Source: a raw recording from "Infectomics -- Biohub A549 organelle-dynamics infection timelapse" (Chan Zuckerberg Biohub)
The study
Live A549 human lung adenocarcinoma cells carrying fluorescent reporters are filmed on Mantis, a label-free and light-sheet microscope, to collect organelle dynamics with and without virus. With this marker there are 4 uninfected fields (well A3) and 16 Zika virus fields, MOI 5 (well B3). Fields of one well may overlap.

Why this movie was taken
It is an uninfected control, with no virus or vehicle added. Left, fluorescence: green, TOMM20 (mitochondria; inferred from the plate name and signal pattern, as the archive labels it G3BP1); magenta, pAL17, a viral infection reporter. From general knowledge, not the record, such sensors are anchored in the endoplasmic reticulum and enter the nucleus once cut by the viral protease. Right: label-free phase of the same field, one plane. 67 frames, 30 min apart, 3 to 36 h after the other wells were infected; 0.227 µm per pixel. Fluorescence is a projection that may not span the whole cell depth, with gamma 0.7 and fixed contrast; bright parts can saturate. Bleaching, drift and focus are not corrected. Nobody chose the recording for what it shows.

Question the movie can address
Without virus, what do the cells, their mitochondria and the reporter signal do over 33 h?

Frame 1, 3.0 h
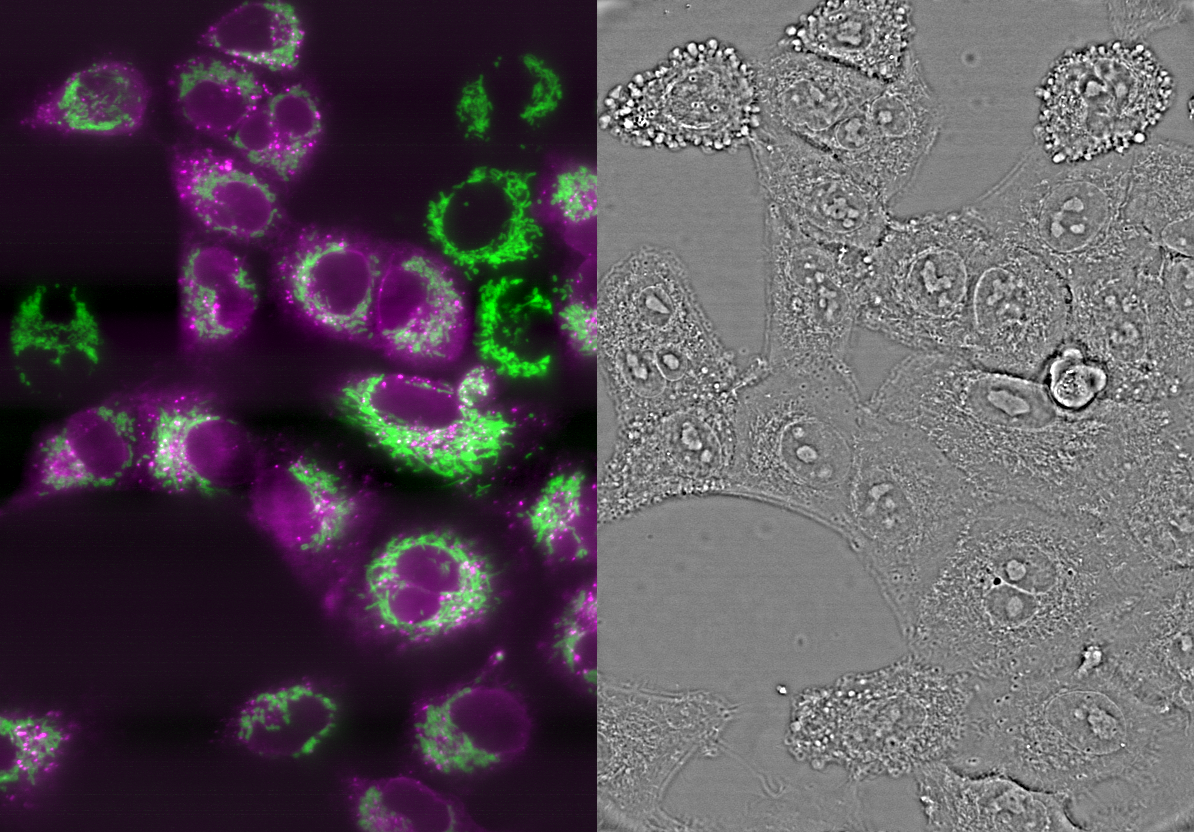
These A549 cells, an epithelial line from a lung adenocarcinoma, form an incomplete sheet with open substrate still available for spreading. In each cell, TOMM20 in the outer mitochondrial membrane marks the network that makes ATP and is continually remodelled by fusion, fission and transport. Sensors like pAL17 are generally tethered to the ER until a flavivirus protease frees a fragment that enters the nucleus. With no virus here, the film tests how much mitochondria, reporter and cell number change on their own.

At 3 h most cells look healthy: they are flat, with clear nuclear outlines and prominent nucleoli, and their mitochondria form short threads packed around or to one side of the nucleus. Reporter level differs between cells; several with bright TOMM20 show almost none, probably because expression is uneven. Where present, it lies in the cytoplasm and in puncta, perhaps lysosomes or aggregates, but also diffusely over many nuclei. Nuclear signal alone therefore cannot mean infection, though haze from cytoplasm above or below may contribute.

One cell has a nucleus divided by a cleft, or two nuclei pressed together. A compact, refractile body beside an elongated nucleus is probably a dying cell or its remains, and a few cells at the sheet's edge have heavily blebbed margins.

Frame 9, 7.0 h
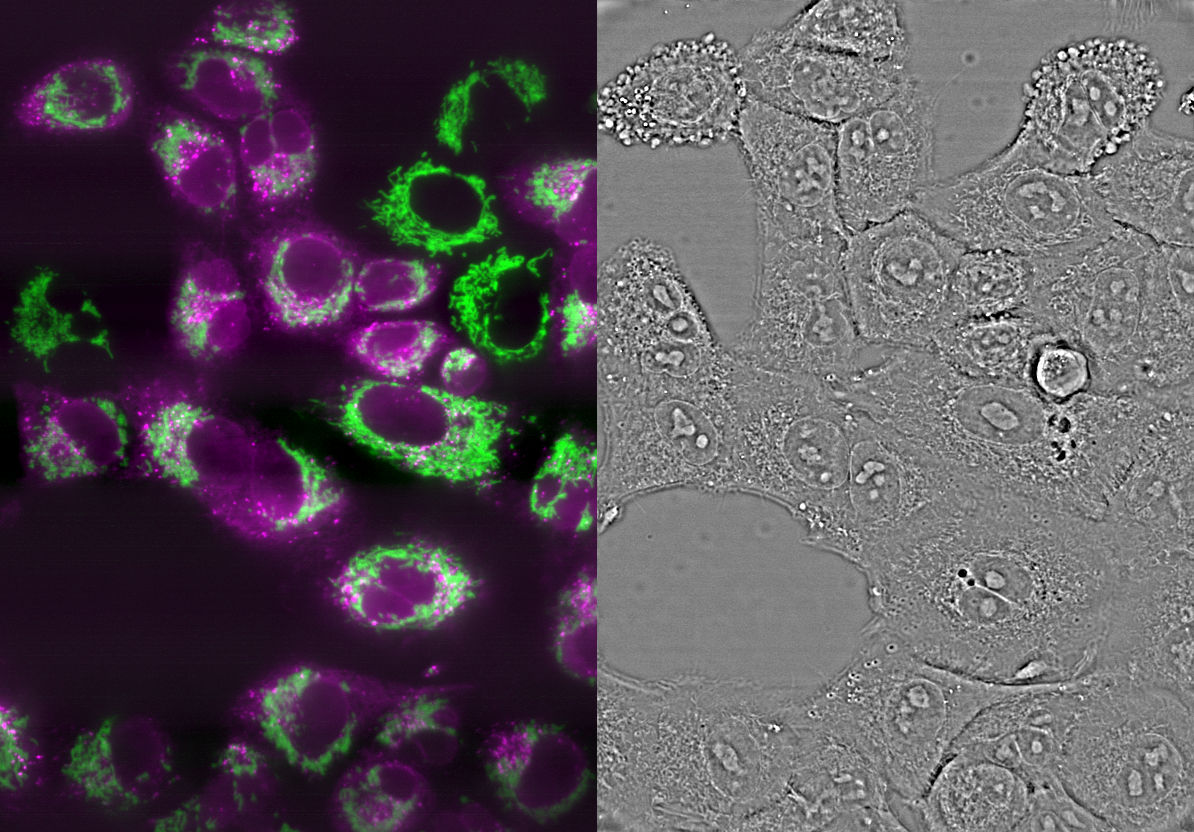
Uninfected cells are proliferating: the right-hand cell of the central pair goes through mitosis. It is still flat at 4.5 h and has rounded up by 5.0 h, its mitochondria crowding around a central region poor in TOMM20 and reporter, probably where condensed chromosomes exclude both. By 5.5 h it is elongated and blebbing at its ends, and by 6.0 h there are two daughters, each with its own mitochondria. They are flattening from 6.5 h, and reporter signal already lies over their nuclei. Mitosis mixes nuclear and cytoplasmic pools, so division may help load the nucleus without protease; haze remains possible.

A blebbed cell in the lower part of the sheet smooths and spreads between 3.5 and 4.5 h, so blebbing there was reversible, probably cortical contractility rather than death. The two upper blebbed cells stay blebbed. Cells have largely covered the lower substrate, partly by moving in from outside the field, while the large gap remains. The compact body persists beside its neighbour, and the cleft-nucleus cell has not divided.

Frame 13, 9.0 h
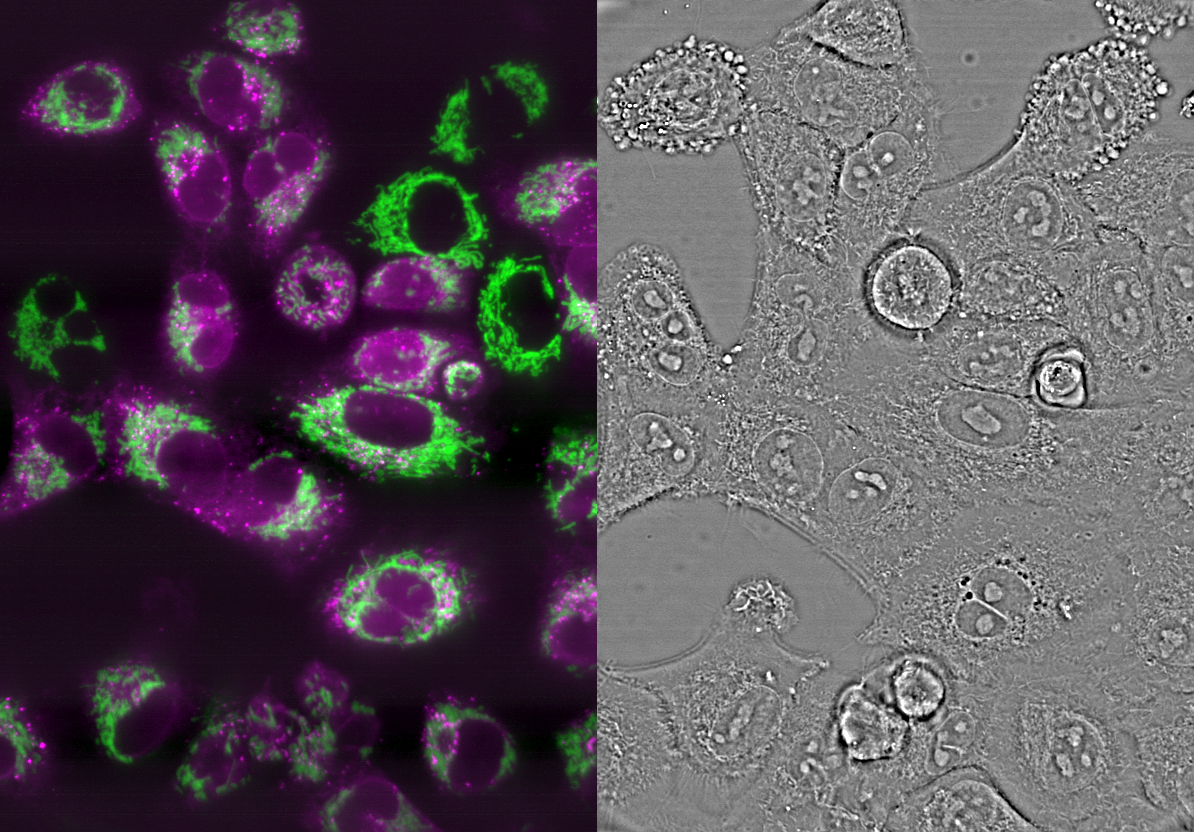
Proliferation continues, with two more cells entering mitosis. The undivided cell of the central pair roughens and contracts at 8.0 h and is round by 8.5 h. It is still round at 9.0 h, its mitochondria ringing a central zone poor in TOMM20, consistent with chromosomes not yet segregated. A lower cell retracts on the same schedule but has made two rounded bodies by 9.0 h, each with mitochondria, so it passed through anaphase and furrowing within one frame interval.

The first pair of daughters has spread, and their nuclei now carry strong, fairly even reporter signal. This supports nuclear loading after division without protease, though cause is not proven. The compact body changes outline but keeps TOMM20 and reporter, so it has not fully disintegrated.

At the gap, a lower cell pushes out a ruffled protrusion after 8.5 h, probably actin-driven exploration. The cleft-nucleus cell keeps two flattened, abutting profiles, each with a nucleolus, which favours two nuclei. The upper cells remain blebbed.

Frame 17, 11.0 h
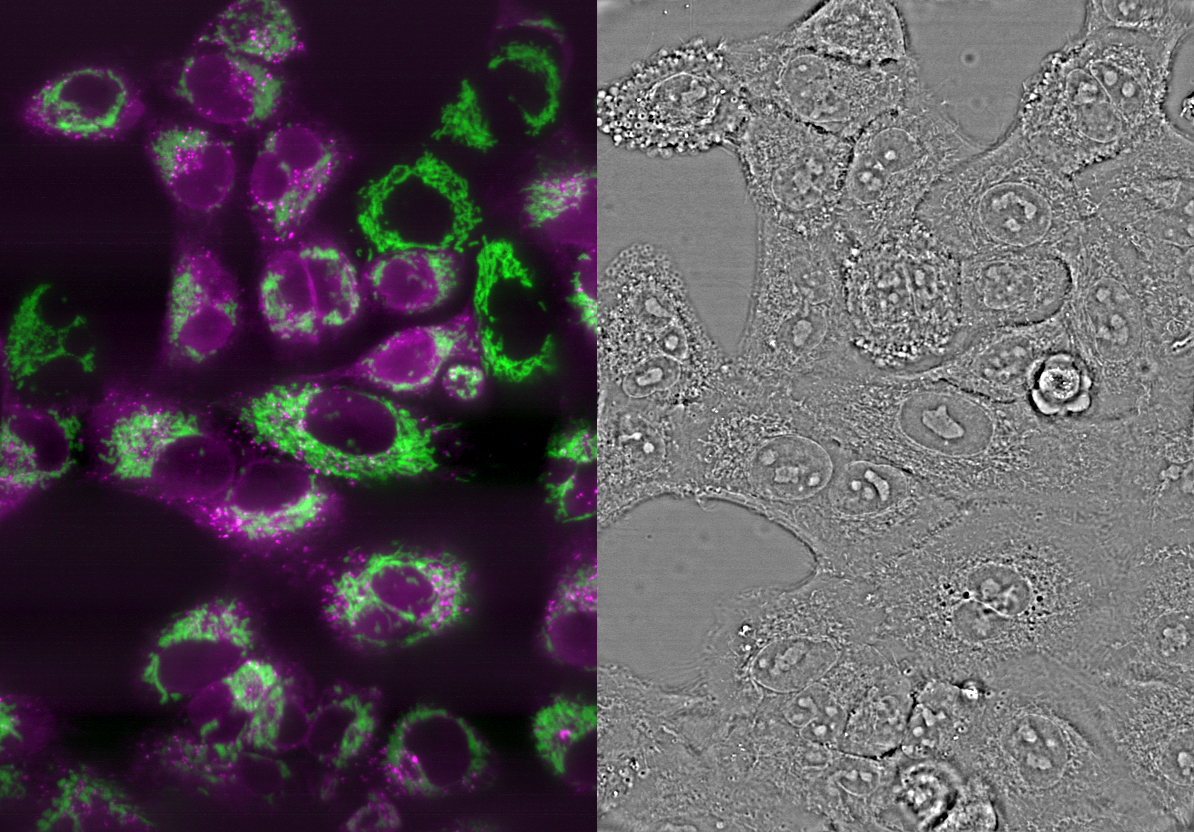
The sheet keeps dividing. The central round cell finishes mitosis between 9.0 and 9.5 h, producing two separate bodies. By 10.0 h they are pressed together inside one blebbed outline, and by 11.0 h two nuclei face each other across a thin line of reporter, with mitochondria around the outside. The line is probably ER or membrane where two daughters meet, but failed abscission leaving one binucleate cell is not excluded. Reporter already lies over both nuclei, again without virus.

The lower daughters flatten from 9.5 h. Beside them, a cell at the field's edge retracts, is round at 10.5 h and looks split into blebbing bodies at 11.0 h.

The gap narrows as the lower cell's protrusion broadens by 9.5 h and its body and nucleus advance, so exploration became migration. The upper right blebbed cell smooths by 11.0 h, another reversible case. The compact body becomes lobed as its TOMM20 ring breaks into clumps, which strengthens the case for dying. In the cleft-nucleus cell, mitochondria now lie along the cleft.

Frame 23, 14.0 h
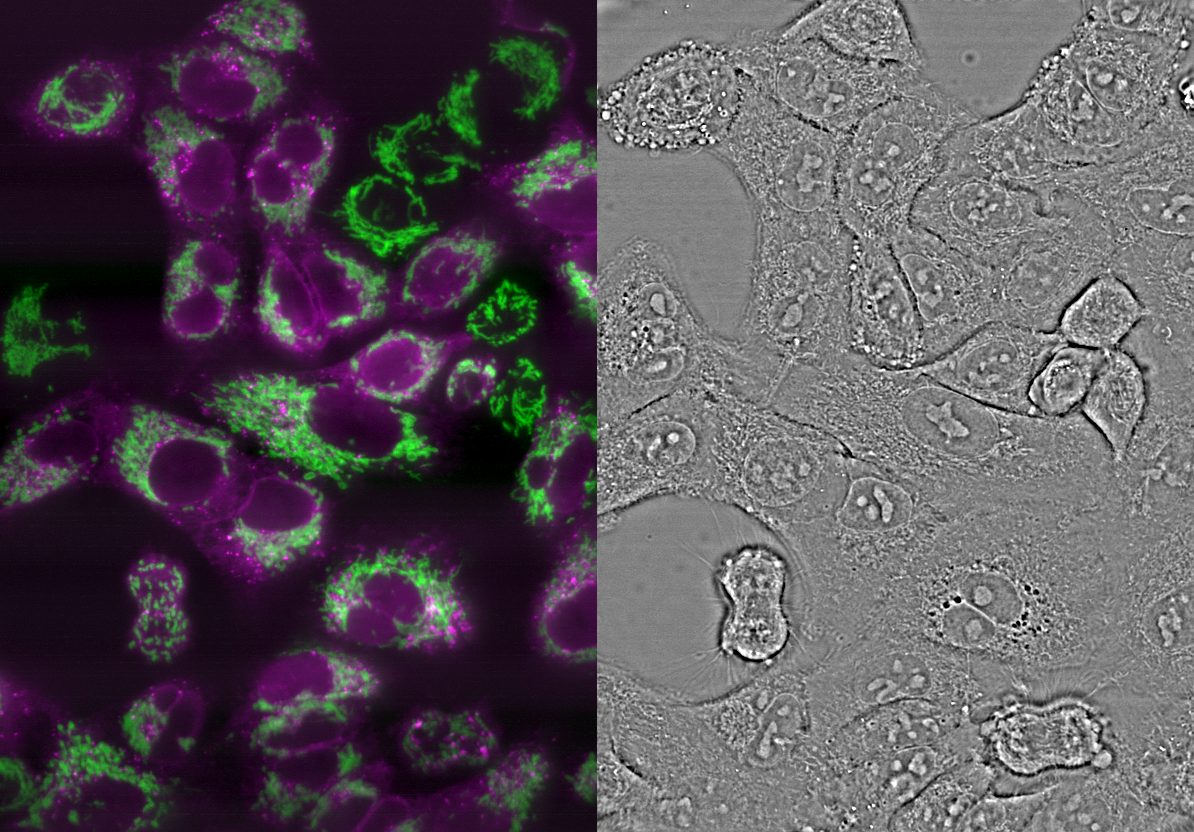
Division now comes in a burst, with four cells entering mitosis. The upper reporter-poor cell contracts at 12.5 h and is two bodies by 13.0 h; its right-hand neighbour is round at 13.5 h and divided by 14.0 h. Their daughters remain nearly reporter-free, so division does not produce nuclear signal where expression is low.

The migrating cell spreads across much of the gap by 13.0 h, then rounds at 13.5 h, reopening it. By 14.0 h its cleavage furrow splits the mitochondria between both halves while thin retraction fibres still reach the substrate. A lower-right cell is round at 13.5 h and elongated at 14.0 h, probably in anaphase. Mitochondrial threads become short fragments in these dividing cells; in other cells, CDK1-activated Drp1 drives such mitotic fission, which helps share them out.

The central pair now flattens as two cells with a clear boundary, making failed abscission unlikely. The cleft-nucleus cell remains undivided. The compact body keeps TOMM20 and enlarges, weakening my case for dying.

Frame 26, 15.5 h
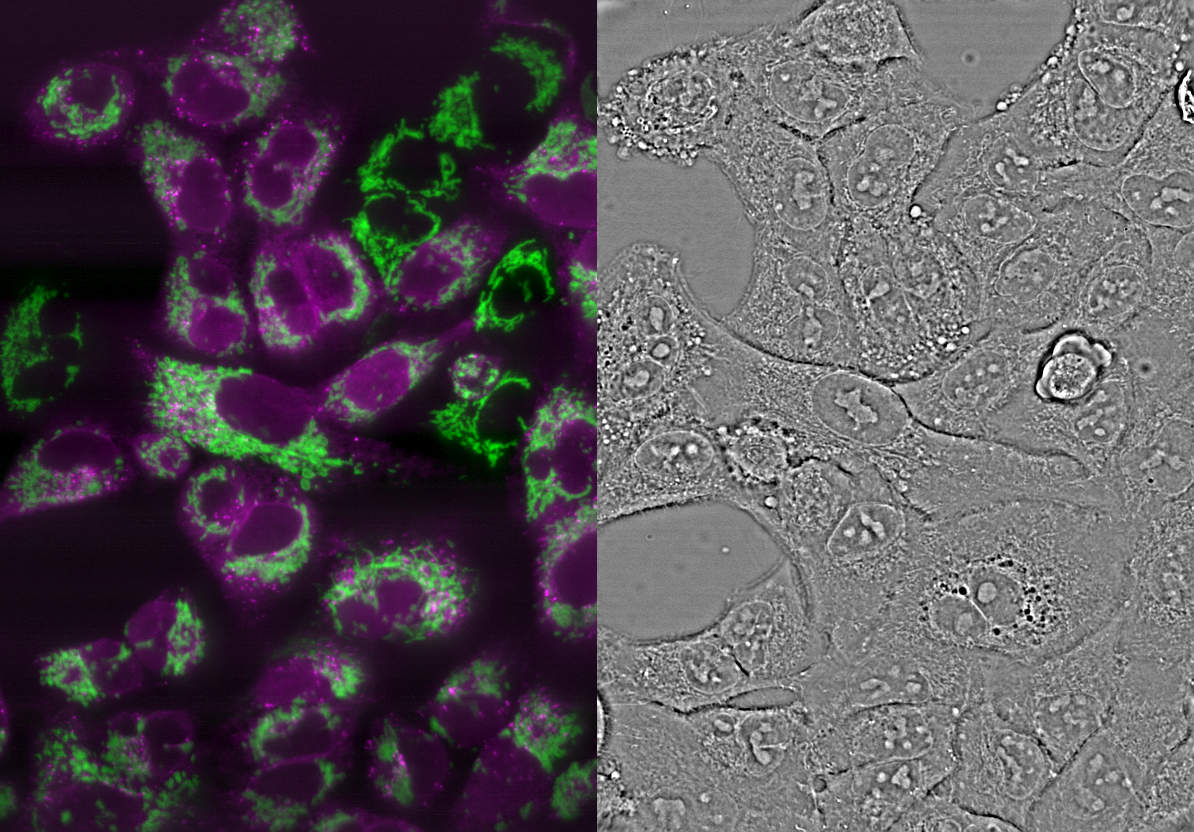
The dividing cells complete the cycle back to spread interphase cells. The migrating cell's daughters stay joined at a narrow neck at 14.5 h, settle by 15.0 h and spread along the gap's lower edge by 15.5 h. The lower-right cell also divides by 14.5 h and its daughters flatten. Their nuclear regions are reporter-poor at first, at about 0.4 to 0.5 of the cytoplasmic level; over the next hour one fills to roughly twice its starting signal while its cytoplasm hardly changes, and the other gains little. Because flattening should reduce overlying haze, the filling one fits nuclear import after the envelope re-forms, without viral protease, but loading is uneven even between sisters.

The reporter-poor daughters re-form mitochondrial threads from fragments by 15.0–15.5 h, probably by fusion as mitotic Drp1 activity falls. Their nuclei remain dark.

Another cell above the gap rounds by 14.5 h and encloses a reporter-poor centre at 15.0 h. By 15.5 h it has made two bodies, the smaller still blebbed and rounder; unequal spreading may explain the difference.

The compact body becomes lobed again but keeps TOMM20, so its fate stays open. The cleft-nucleus cell does not divide.

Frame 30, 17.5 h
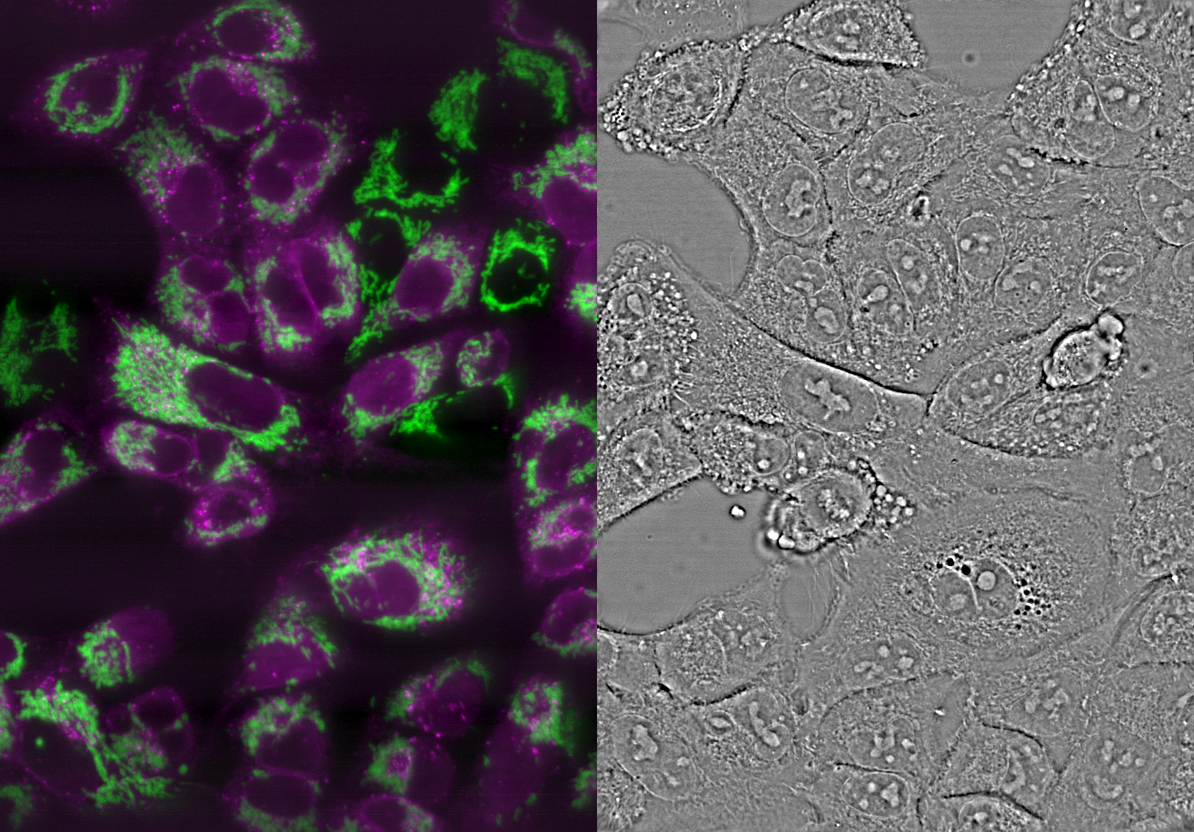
The newest cell above the gap completes division: its small blebbed daughter smooths and spreads by 16.5 h, with reporter outlining its nucleus, while the other daughter settles beside it. Their unequal appearance at 15.5 h therefore reflected spreading speed, not failure of one. At the right edge, another cell is round at 16.0–16.5 h, has split by 17.0 h and is flattening by 17.5 h, so proliferation continues.

The cell below those daughters changes abruptly. It stays flat to 16.5 h, pulls in its margins by 17.0 h leaving retraction fibres, and is compact and blebbed at 17.5 h. Actomyosin contraction probably outpaced adhesion release. Its nuclear region still looks bounded at 17.0 h, so this may be prophase rounding, but reversible contraction or early death remains possible.

The compact body keeps TOMM20 while its blebs change, which fits a contractile live cell better than inert remains, though dying cells also bleb. The cleft-nucleus cell still does not divide.

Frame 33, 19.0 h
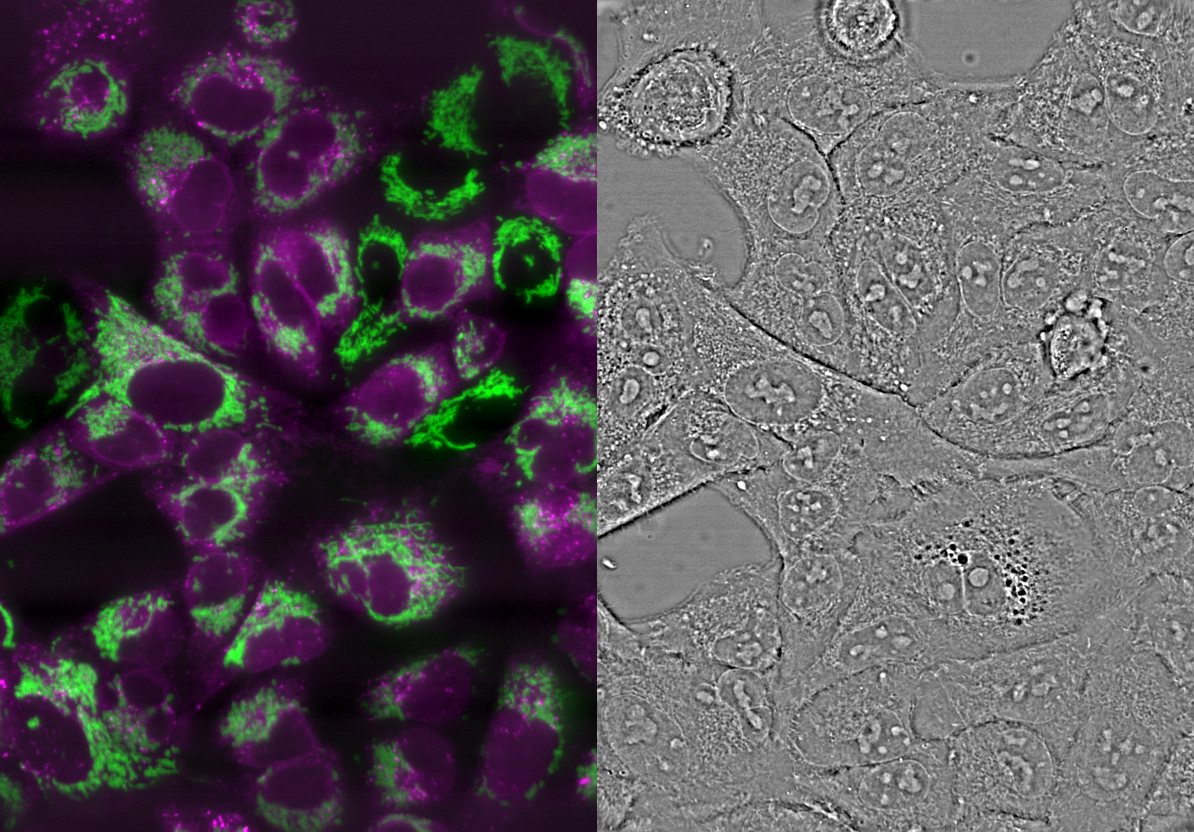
The contracted cell beside the gap did not die. By 18.0 h its compact shape has given way to spreading cells, with one more nucleus here than at 17.5 h. By 19.0 h both candidate daughters are flat, with mitochondria around their nuclei and reporter over them. Division is likely, but the frames show no furrow, and a neighbour hidden underneath is possible. Half an hour is also short if the nucleus was still intact at 17.5 h.

At the sheet's upper edge, one cell rounds by 18.5 h and stays round, probably in mitosis. Its blebbed neighbour contracts by 19.0 h, perhaps also entering mitosis.

The compact body becomes angular at 18.5 h, as if pulling on attachments, then lobed again, which fits a live contractile cell but does not exclude slow death.

The cleft-nucleus cell remains undivided, and its dark perinuclear vesicles become more numerous on one side. Dense nucleoli look bright here, so these are probably fluid-filled vacuoles, perhaps endosomal, although defocus can invert contrast.

